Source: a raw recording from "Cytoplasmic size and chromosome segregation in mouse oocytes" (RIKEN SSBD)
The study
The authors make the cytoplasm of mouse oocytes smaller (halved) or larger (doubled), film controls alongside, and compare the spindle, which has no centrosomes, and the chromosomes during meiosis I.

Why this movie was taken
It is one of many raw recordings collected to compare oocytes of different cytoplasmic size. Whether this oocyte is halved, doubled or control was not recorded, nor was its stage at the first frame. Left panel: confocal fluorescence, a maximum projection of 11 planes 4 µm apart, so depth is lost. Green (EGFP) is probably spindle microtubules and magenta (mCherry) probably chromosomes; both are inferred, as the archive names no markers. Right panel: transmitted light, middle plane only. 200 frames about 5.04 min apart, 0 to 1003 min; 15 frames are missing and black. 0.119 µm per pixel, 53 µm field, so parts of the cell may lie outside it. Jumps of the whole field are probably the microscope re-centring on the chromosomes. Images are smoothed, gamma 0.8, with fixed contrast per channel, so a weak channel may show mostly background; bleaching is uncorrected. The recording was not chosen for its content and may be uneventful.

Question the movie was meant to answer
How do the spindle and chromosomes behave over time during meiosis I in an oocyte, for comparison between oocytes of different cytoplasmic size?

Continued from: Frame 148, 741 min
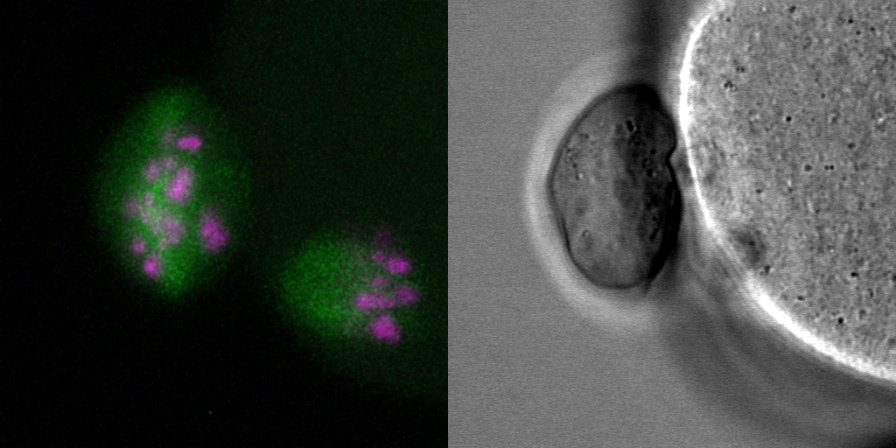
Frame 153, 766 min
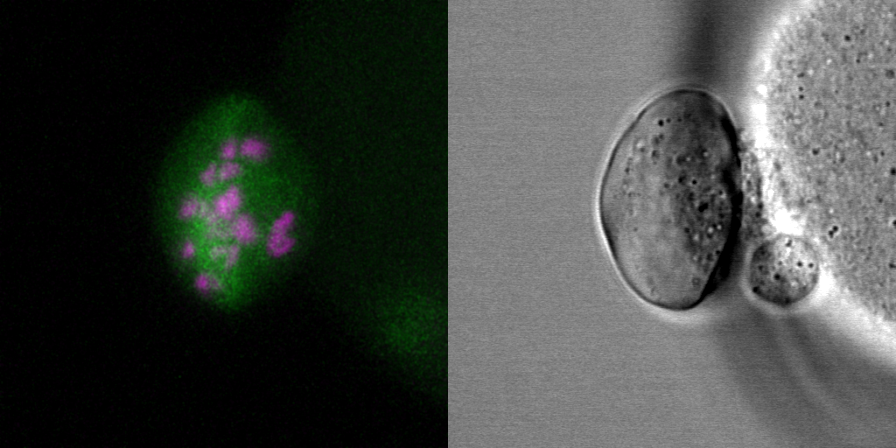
The polar body keeps its chromosomes condensed and scattered, with no sign of a nucleus or a bipolar spindle. Roughly ten bodies hold nearly the same arrangement throughout, including a two-lobed one at the oocyte-facing side that may be a dyad or two overlapping chromosomes. Persistent Cdk1 activity probably keeps them condensed, while tubulin in this small cell stays a haze, only slightly denser among the chromosomes.

The oocyte's chromosomes remain a single group beside one spindle half until 751 min, showing no anaphase II. They fade by 756 min and only dim tubulin signal remains at 766 min. Imaging has probably followed the polar body into another depth, so this is not spindle disassembly, and the oocyte's later state is unknown.

The same focus change brings the small fragment back, 8–9 µm across, with a complete outline in the cleft between the two cells. It contains granules but no detectable chromatin, suggesting a cytoplasmic fragment rather than a chromosome-bearing daughter. Fine granular material beside it may be membrane debris.

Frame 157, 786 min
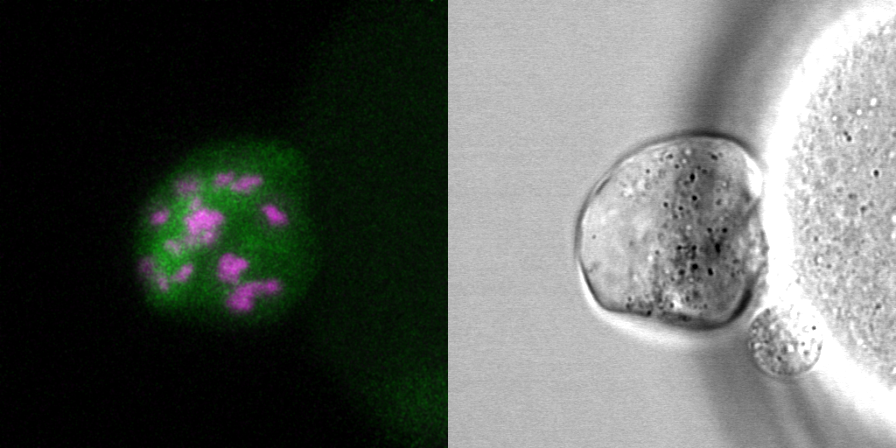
The polar body rolls against the oocyte and probably also rounds up, changing from a flattened profile of about 26 by 17 µm to a broader one of about 23 by 22 µm, mostly between 771 and 781 min. The two-lobed chromatin body swings about 30° around the central cluster, and several neighbours turn the same way, so whole-cell rotation explains this better than chromosome transport. Their wider spacing probably means a broader face is now in view.

The chromosomes stay condensed and scattered through uneven tubulin haze, with no nucleus or spindle. The polar body's oocyte-facing side now fills much of the cleft and shows membrane folds by 776 min, suggesting a pliable cortex deforming against the oocyte. The small fragment shifts about 5 µm along the cleft relative to the polar body and keeps its outline, further supporting separation. The oocyte's meiosis II state remains out of view.

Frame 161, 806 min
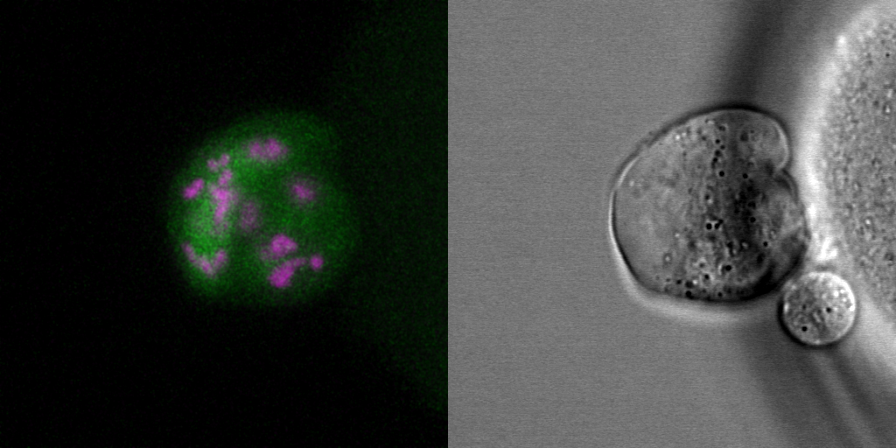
The polar body develops a cleft on its oocyte-facing side while its chromosomes stay condensed and scattered. Its outline there bulges by 791 min, and by 796 min a sharp notch sets off a smooth lobe roughly 6–7 µm wide that persists to 806 min. The tubulin haze carries a matching indentation, so this is probably real cell shape rather than focus alone. Local cortical contraction or a slow bleb could produce it, as could contact with the oocyte; rotation may also have exposed an existing fold. The lobe contains no obvious chromatin and no spindle midzone lies across the notch, so nothing indicates a second division.

The rolling seen earlier has largely stopped: chromosomes keep their neighbours, and the cell still measures about 23 µm across. The central cluster elongates, compacts and elongates again as focus changes, so this is not directed transport. No nucleus or spindle forms. The fragment keeps its size and complete outline, remaining beside the polar body, and the oocyte's chromosomes are still out of view.

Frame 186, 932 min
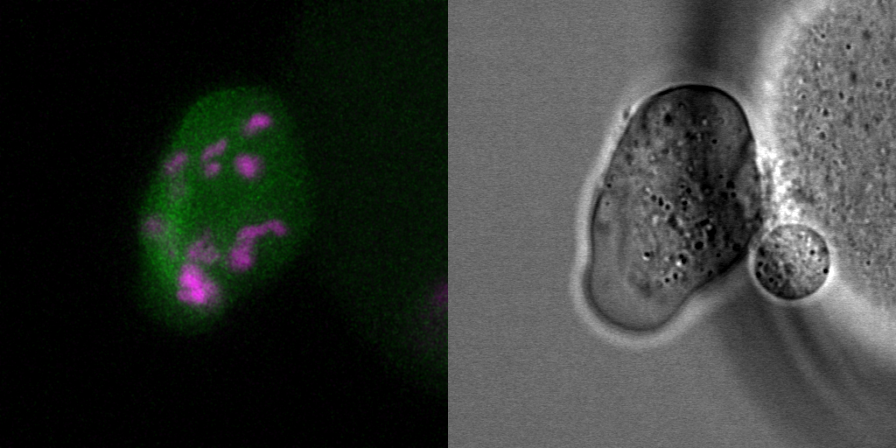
The polar body deforms strongly without dividing. It keeps its notch until about 852 min, then lengthens gradually from a 23 µm round profile to about 29 by 20 µm at 912 min. Chromosomes turn and shift with the cell while largely keeping their neighbours, suggesting rolling combined with real deformation. The notch flattens from 862 min and is gone by 897 min, so it was a reversible bleb or fold, not a furrow.

A new lobe bulges between 887 and 897 min from the end away from the notch. It is smooth and granule-poor, grows to about 9 µm wide by 912 min and persists to 932 min. This looks like a large bleb, where pressure from cortical contraction probably pushes cytoplasm through a weak region. Small projections and vesicles lie along the opposite end of the surface; they could be shed membrane or tiny blebs, perhaps early degeneration, though the chromosomes stay condensed and the outline continuous.

A bright chromatin cluster lies near the lobe's base. Tubulin is denser along one side of the cell, and by 922–932 min a faint strand runs there past several chromosomes, but there is no bipolar spindle or nucleus. The fragment stays intact. At 932 min chromatin signal appears at the field edge within the oocyte, probably its meiosis II chromosomes, but too little shows to judge their state.

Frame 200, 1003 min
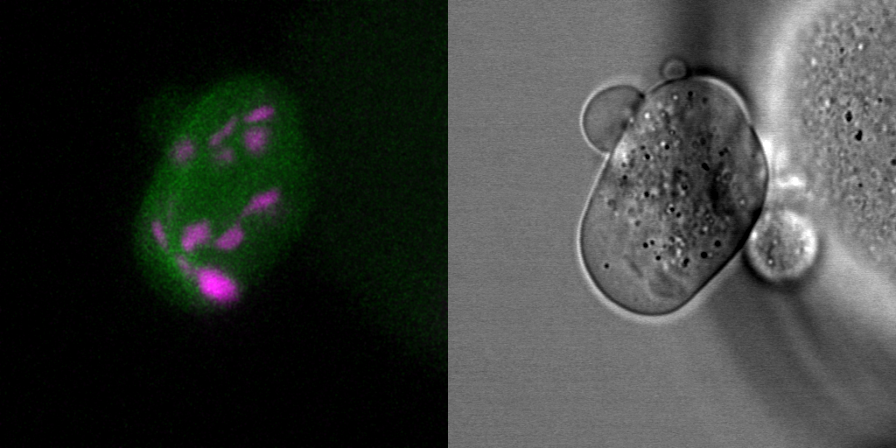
The polar body is blebbing again at the end opposite its large lobe, and still does not divide. Only tiny vesicles sit there until 958 min. By 968 min a bleb about 5 µm wide has emerged, and by 1003 min it is a smooth, granule-free sphere of 7–8 µm, with a second near 3 µm beside it. The larger one holds faint tubulin haze but no chromatin, so soluble cytoplasm probably entered where membrane detached from a weakened cortex. The earlier lobe meanwhile merges into a smoother outline, suggesting that pressure and cortical weakness shift around the cell. Degeneration is possible but unproven.

The chromosomes keep their arrangement and stay condensed, without a nucleus. The bright cluster becomes one compact body, though focus contributes. The faint tubulin strand along one side persists among nearby chromosomes, so some microtubules still assemble, but they make no bipolar spindle. The fragment stays intact. The oocyte's chromosomes are out of view again, so its metaphase II arrest remains unconfirmed as recording ends.

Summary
A mouse oocyte divides without centrosomes: microtubules assemble around the chromosomes, and motors probably sort them into two poles. Here the nucleus broke down between 45 and 50 min. Microtubules gathered among condensing bivalents by 66–71 min, and the poleless mass became an elongated, probably bipolar spindle by 166–192 min. Bivalents spread as it lengthened, congressed into a loose plate by 267–318 min, and repeatedly left and rejoined it from 338 to 499 min. The spindle meanwhile edged sideways toward the cortex. All bivalents were aligned at 509 min, and homologues had separated by 514 min, probably after APC/C and separase activation. The spindle then turned from parallel to perpendicular to the cortex while a polar body bulged out. A furrow squeezed the central spindle to a stalk by 605 min, although abscission was never seen. The oocyte rebuilt a barrel-shaped spindle by 625–635 min without forming a nucleus, probably because Cdk1 activity persisted or returned, and laid it parallel to the cortex by 655–660 min. Its chromosomes showed no anaphase II while in view, until about 751 min. The polar body kept condensed chromosomes, changed shape repeatedly and was blebbing at 1003 min.

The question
The movie partly answers the question. It clearly gives one oocyte's sequence: assembly (66–192 min), congression (192–338 min), unstable alignment (338–499 min), a full plate (509 min) and anaphase (by 514 min), about 7.7 hours after envelope breakdown. Two other recordings of the set, also of unrecorded group, took about 6.3 and 8.3 hours. The spindle lengthened to about 35 µm, then shortened to about 27 µm; one chromosome trailed in anaphase and rejoined its set by 524–529 min. The frames at 318 and 559 min show the loose plate and the separated sets. The movie cannot answer the size comparison: the group is unrecorded and this is one cell. Its fitted diameter, about 73 µm, lies in the usual 70–80 µm range of mouse oocytes (PMC4728387), which suits an unmanipulated cell but does not prove it. Projection also prevents proof of correct segregation, attachment state or checkpoint timing, and the marker identities are inferred.

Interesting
1. The polar body built no clear bipolar spindle from 605 to 1003 min, while the oocyte rebuilt one within about 30 min of the stalk narrowing. Polar bodies in three other recordings of the set gathered tubulin into elongated arrays, and one of them divided, so small volume alone is an unlikely cause. Missing organizing centres, altered Cdk1 activity or degeneration remain possible. The difference is clear, its cause unknown. Cdk1 reporters, organizing-centre labels and viability dyes would test it.

2. Single bivalents kept leaving the plate, the last at 494–499 min, yet anaphase came within about five minutes of the first frame with all aligned. This fits a checkpoint that waits for every bivalent; in halved mouse oocytes even one bivalent can delay anaphase (PMC3220673). The order of events is clear, but it is one cell, projection could hide a misaligned bivalent, and the checkpoint link is a guess. Tracking kinetochores in 3D with a Mad2 or securin reporter in size-matched groups would test it.

3. The meiosis I spindle lay within about 20° of parallel to the cortex from 192 to 514 min, then reached about 80° by 534 min. Two bulges formed beside it; one became the polar body and the other probably the small fragment. Most mouse oocytes in one study began anaphase I with a perpendicular spindle (PMC6168559), so this resembles meiosis II. Rotation relative to the cell edge is well supported, though depth is lost and its force is unseen. Full 3D imaging with a membrane label, and acute actin or myosin inhibition, would test the mechanism.

